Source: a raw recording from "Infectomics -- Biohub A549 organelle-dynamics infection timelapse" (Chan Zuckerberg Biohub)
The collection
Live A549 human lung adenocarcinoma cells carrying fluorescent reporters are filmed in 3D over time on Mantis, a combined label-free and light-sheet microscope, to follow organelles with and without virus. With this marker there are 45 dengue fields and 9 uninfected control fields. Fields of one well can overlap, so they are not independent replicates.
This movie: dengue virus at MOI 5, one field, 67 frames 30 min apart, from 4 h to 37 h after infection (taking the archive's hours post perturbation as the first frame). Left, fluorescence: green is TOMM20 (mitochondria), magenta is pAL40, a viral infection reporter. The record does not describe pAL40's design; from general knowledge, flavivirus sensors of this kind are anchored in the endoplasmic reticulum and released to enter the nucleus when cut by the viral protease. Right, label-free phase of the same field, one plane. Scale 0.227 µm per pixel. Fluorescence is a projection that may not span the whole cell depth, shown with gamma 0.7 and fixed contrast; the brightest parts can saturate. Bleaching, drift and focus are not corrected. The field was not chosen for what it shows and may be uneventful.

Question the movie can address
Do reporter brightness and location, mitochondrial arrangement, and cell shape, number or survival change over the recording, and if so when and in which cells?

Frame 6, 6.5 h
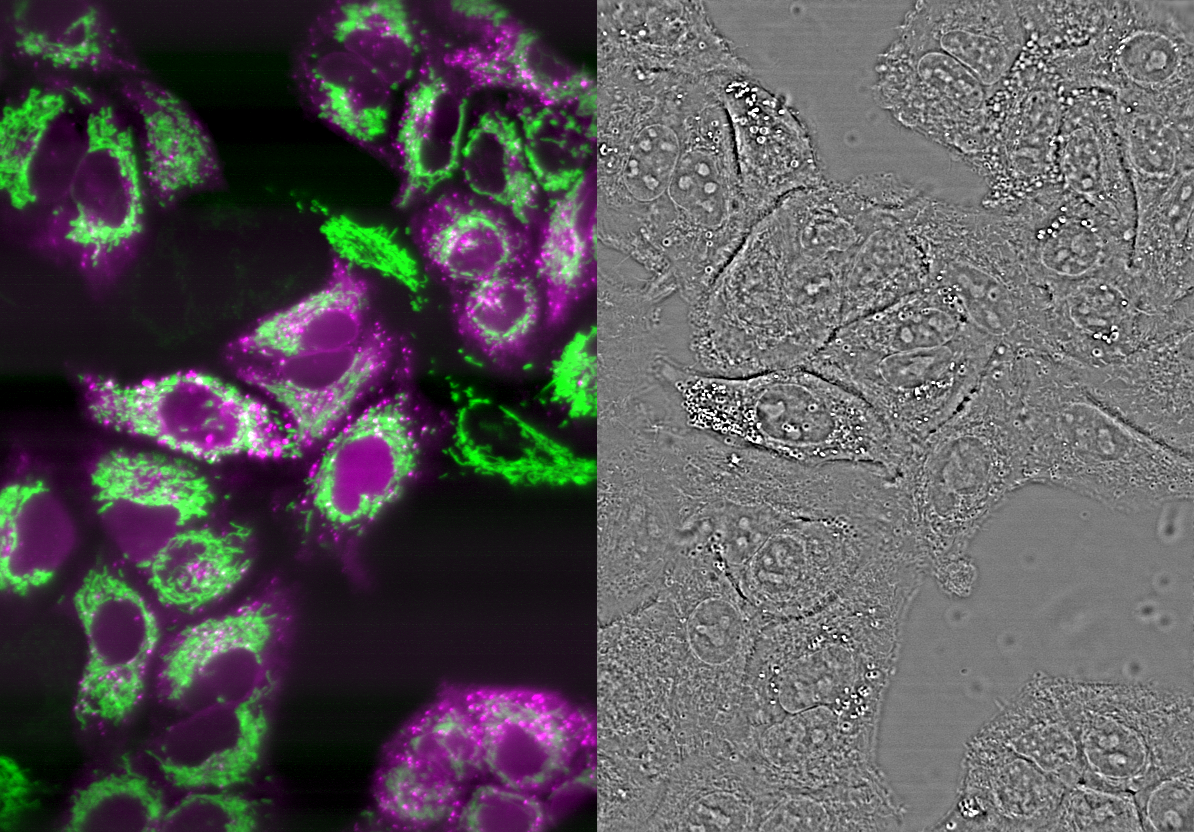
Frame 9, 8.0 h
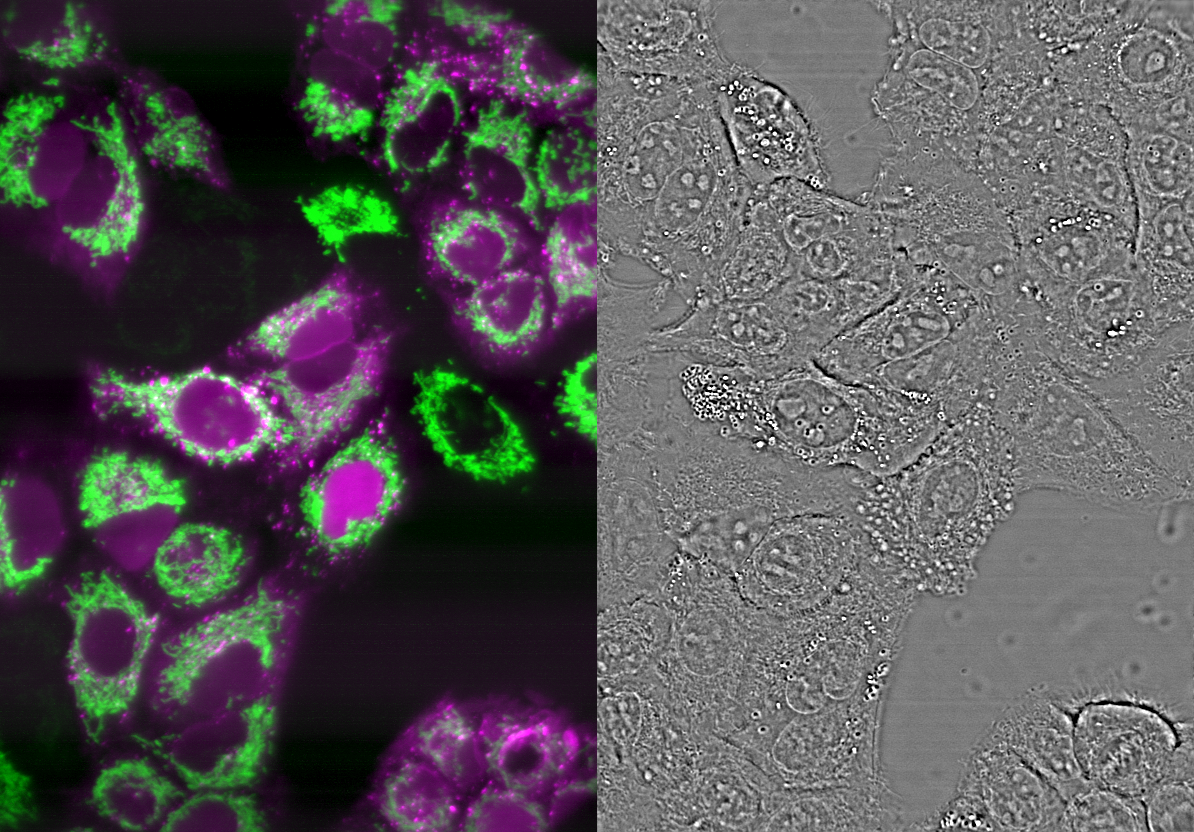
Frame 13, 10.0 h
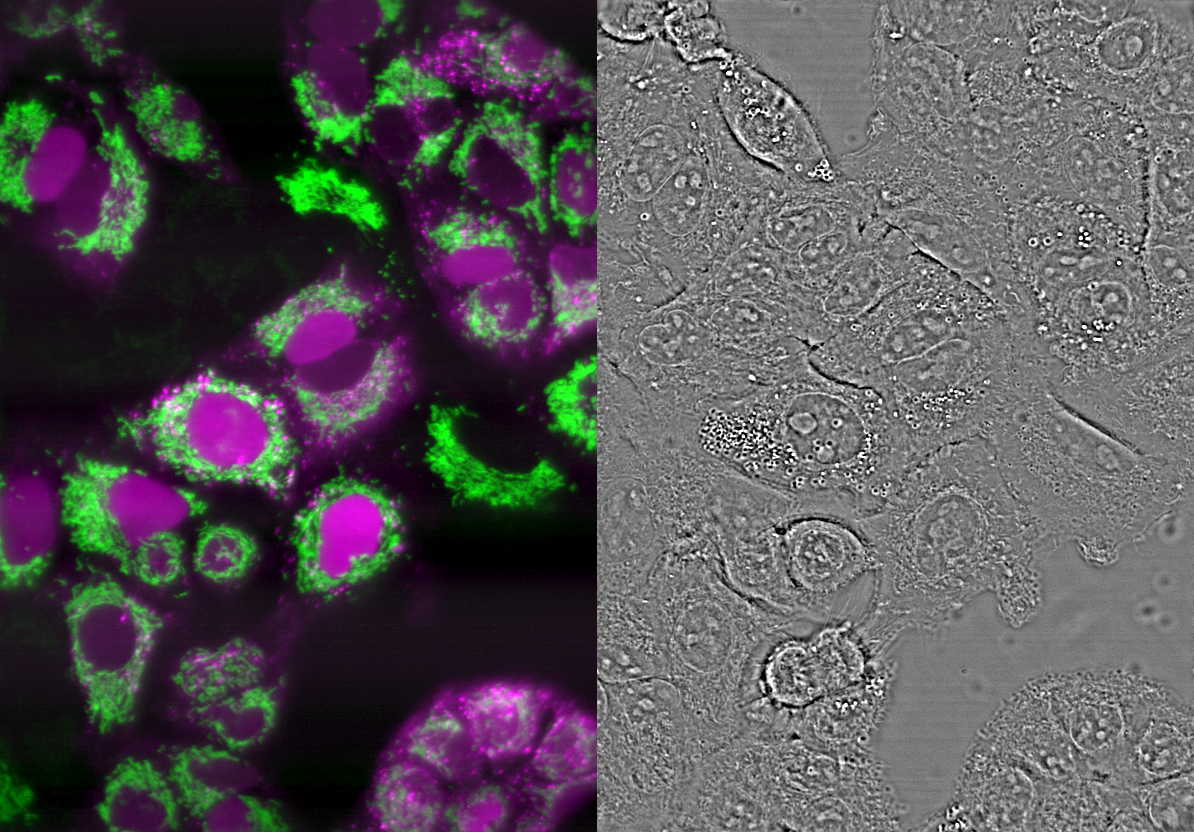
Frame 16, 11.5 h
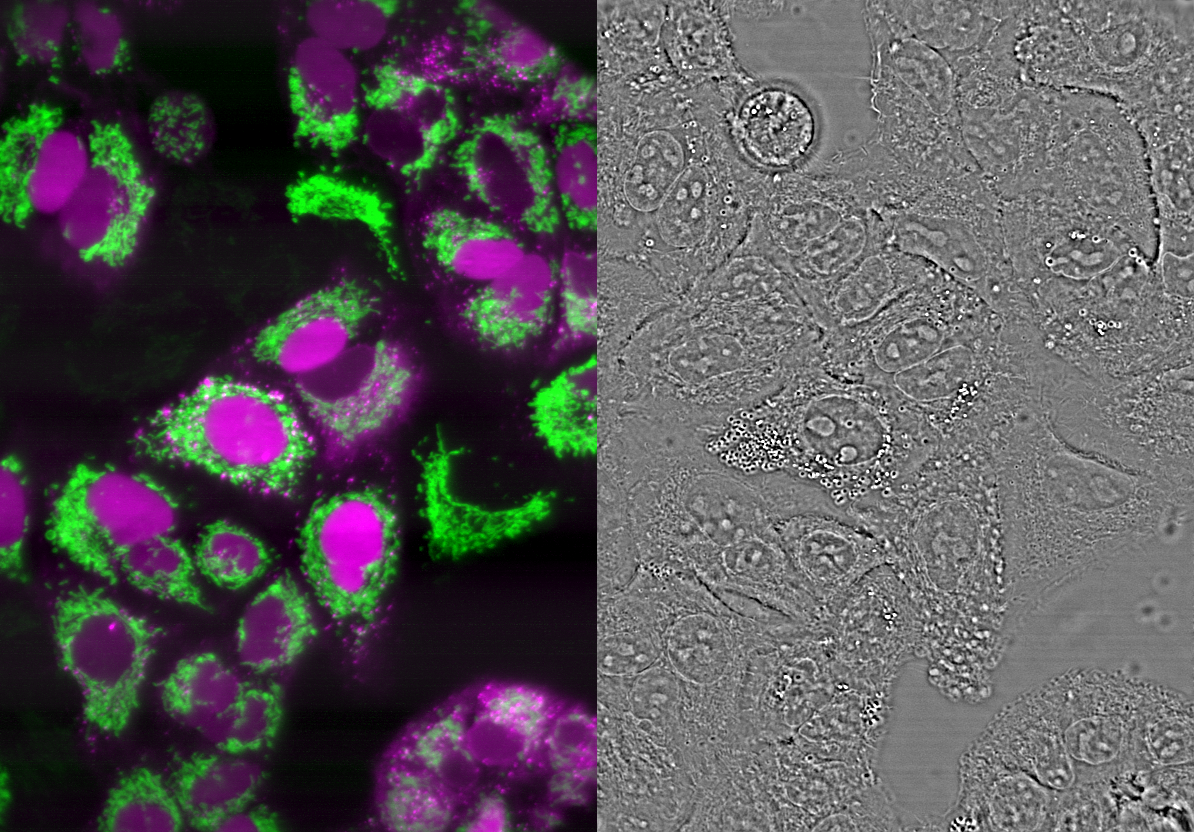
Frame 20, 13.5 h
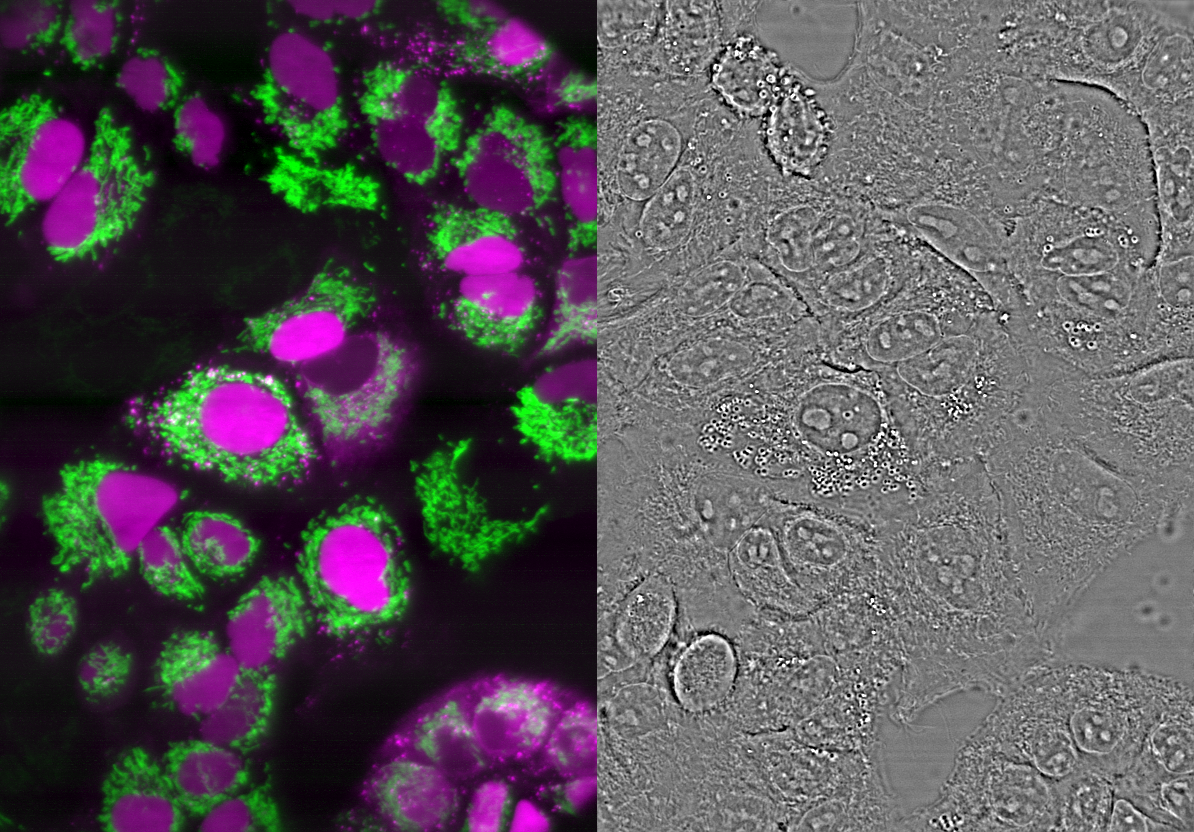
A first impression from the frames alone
Sister cells born after infection switch on the presumed protease signal about 3 h apart. Seen: the mother divides at about 5.5 h. One daughter's nucleus fills with pAL40 by about 9.5 h, while the other lags until about 12 to 13.5 h; afterwards both are similarly bright. Inference: both daughters inherit the same genome, reporter expression and exposure, so a lag this long could come from unequal partition of incoming viral genomes or early replication membranes at mitosis. Few founding genomes would make this lottery strong even at MOI 5. The apposed upper-left pair shows a similar lag, yet its two cells enter mitosis within about 30 min of each other, so cycle timing matches while reporter timing does not.

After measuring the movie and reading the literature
Infected sister cells switch on two hours apart
After one dengue-exposed cell divided, the infection signal filled one daughter's nucleus about two hours before the other's, but in four of the six sister pairs that could be timed clearly the two cells switched on within an hour of each other, and the cause of the wide gaps was not tested.

In this dengue-exposed A549 field, a cell rich in the pAL40 reporter divides at 5.5 h, and its daughters then behave differently. Their nuclei start with similar reporter signal. The upper one begins to fill at about 8.5-9 h and the lower at about 10-10.5 h. Half-rise is 10.65 h and 12.57 h, a lag of 1.9 h (1.7-2.2 h over disk placements). By 16 h they are equal. The event is real; the first reader's 3 h is too long.

The cause is untested. No viral RNA, protein or replication membrane was imaged, and that the signal reports viral protease is itself inferred: the record does not describe pAL40, though a published dengue reporter of this type behaves similarly (PMC9640912).

The reporter or the optics alone are unlikely to make the lag. Nuclear start and end levels match, and the lower daughter's cytoplasm also empties later, though by a noisier 1.2 h. The images are projections, mitochondria overlie the lower nucleus, and the nuclei briefly overlap, so the exact figure could shift. One binucleate cell in another well filled both nuclei together, and nuclei in the uninfected movie viewed stayed dark.

Is such a gap typical of sisters? In six readable pairs whose division was filmed, from two movies, half-rise gaps were about 2.0, 0.5, 0.1, 3.7, 0.8 and 0.1 h: 2 of 6 wide, 4 of 6 under an hour. On clock time the median, 0.7 h, is smaller than the 2.1 h between non-sisters (p 0.01 median, 0.035 mean). Three results weaken this. After allowing for time of birth, p is 0.09 and 0.18, so sisters may look alike only because they were born together. At a fixed signal level, five pairs gave 2.0, 0.0, 1.2, 4.8 and 0.9 h, p 0.048 and 0.078. The pairs were hand tracked and chosen after seeing the traces. The reader's second pair lags by 1.8 h, but its division precedes the movie.

The proposed lottery, in which mitosis deals viral genomes unequally, is not excluded for the two wide pairs. Late entry, cell size, host response or chance in the first replication rounds would look the same. I put it at about 15% as the main cause.

Variation in early viral replication is established, and sister differences in antiviral response are cited in PMC10627821. I found no sister-to-sister timing of a flavivirus reporter in a limited search. What remains new is one well-measured pair and a six-pair comparison.

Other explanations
1. Unequal partition of incoming genomes or replication membranes at mitosis (about 15% as the main cause of this lag). For: division precedes the signal; 2 of 6 readable pairs have gaps of about 2 h or more; nuclear reporter levels match. Against: 4 of 6 pairs are within 0.8 h by half-rise. No viral RNA, protein or membrane was imaged, so it is untested.
2. Entry or infection completed after division, independently in each daughter (about 10%). For: residual virus may persist. Against (inference): onset about 3 h after division is early for a wholly new infection. Not excluded; the birth-time-corrected test fails to separate sisters from non-sisters.
3. Different cell size, nuclear import or host state (included in the generic variation). The lower daughter rises more slowly as well as later. Volume was not measured.
4. Unequal reporter inheritance, focus, projection or overlap (about 5%). Against: matched nuclear start and end levels and later cytoplasmic loss in the lower cell. For: total reporter was not measured, and mitochondria overlie the lower nucleus.
5. Binucleate cell with one cytoplasm: opposed by two rounded daughters at frames 4-5 and by the one synchronous binucleate cell. No membrane marker was shown, so a residual bridge is not excluded.

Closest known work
Nearest opened: PMC9640912 (passages opened), an ER-anchored reporter with live DENV imaging in U2OS cells; nuclear translocation starts at about 8 h and is half-maximal at about 14 h on average, none in mock. Same kind of signal and timing; the passages returned for 'daughter', 'divid' and 'mitosis' described no sister comparison.
PMC10627821 (passages opened): EMCV live single-molecule imaging; replication rates vary between cells early on, and it cites heterogeneity of the antiviral response in sister cells. Closest in idea, but another virus, and the cited sister result concerns antiviral response, not onset of a viral protease signal.
Left as new: sister-to-sister timing of a dengue reporter, in six readable pairs from two movies.
PMC12197577 (passages opened): review of Flaviviridae live imaging; no sister timing in the passages returned.
PMC8402812 (passages opened): review of infection variability; the passages returned do not treat sister onset.
PMC8100109 (search abstract only): single-cell poliovirus kinetics, no sister comparison in the abstract.
PMC6146703 (search abstract only): adenovirus genomes attach to mitotic chromatin, facilitating equal distribution to daughters; a DNA virus.
PMC11209313 (search abstract only): cell division-mediated spread of delta-like agents; not a timing comparison.

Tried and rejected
- All ten tracked pairs: sister median 0.7 h vs 1.7 h for non-sisters in the same movie; shuffling within movies gave p 0.03 (median) and 0.01 (mean). Not relied on: four pairs (F, G, I, J) were then dropped, after seeing the traces. F, G and J are shallow or non-monotonic, so their half-rise times mean little; I is readable with a small gap (0.3 h), so dropping it does not favour similarity.
- Fixed level 0.45: 5 of 10 pairs never have both cells reach it. In the other five the sister median is 1.2 h vs 4.5 h for same-movie non-sisters, p 0.048 (median), 0.078 (mean).
- The six-pair test used half-rise times typed in and rounded, with pair A at 2.0 h (measured 1.9 and 2.2 h), and shuffled across both movies.
- Gaps under 0.5 h are below the frame interval.
- Apposed pairs in A4 and mid-field in the main movie show long lags by eye, but their divisions were not filmed, so they were not counted; this could have removed wide-gap sisters.
- Pairs judged by eye to come from already-positive mothers were not tracked.
- One binucleate disk at frame 16 lay off-centre; adjacent frames agree.
- My earlier statement that the upper-left cells enter mitosis about 1 h apart, 'not within 30 min', is withdrawn: the even frame was not examined.

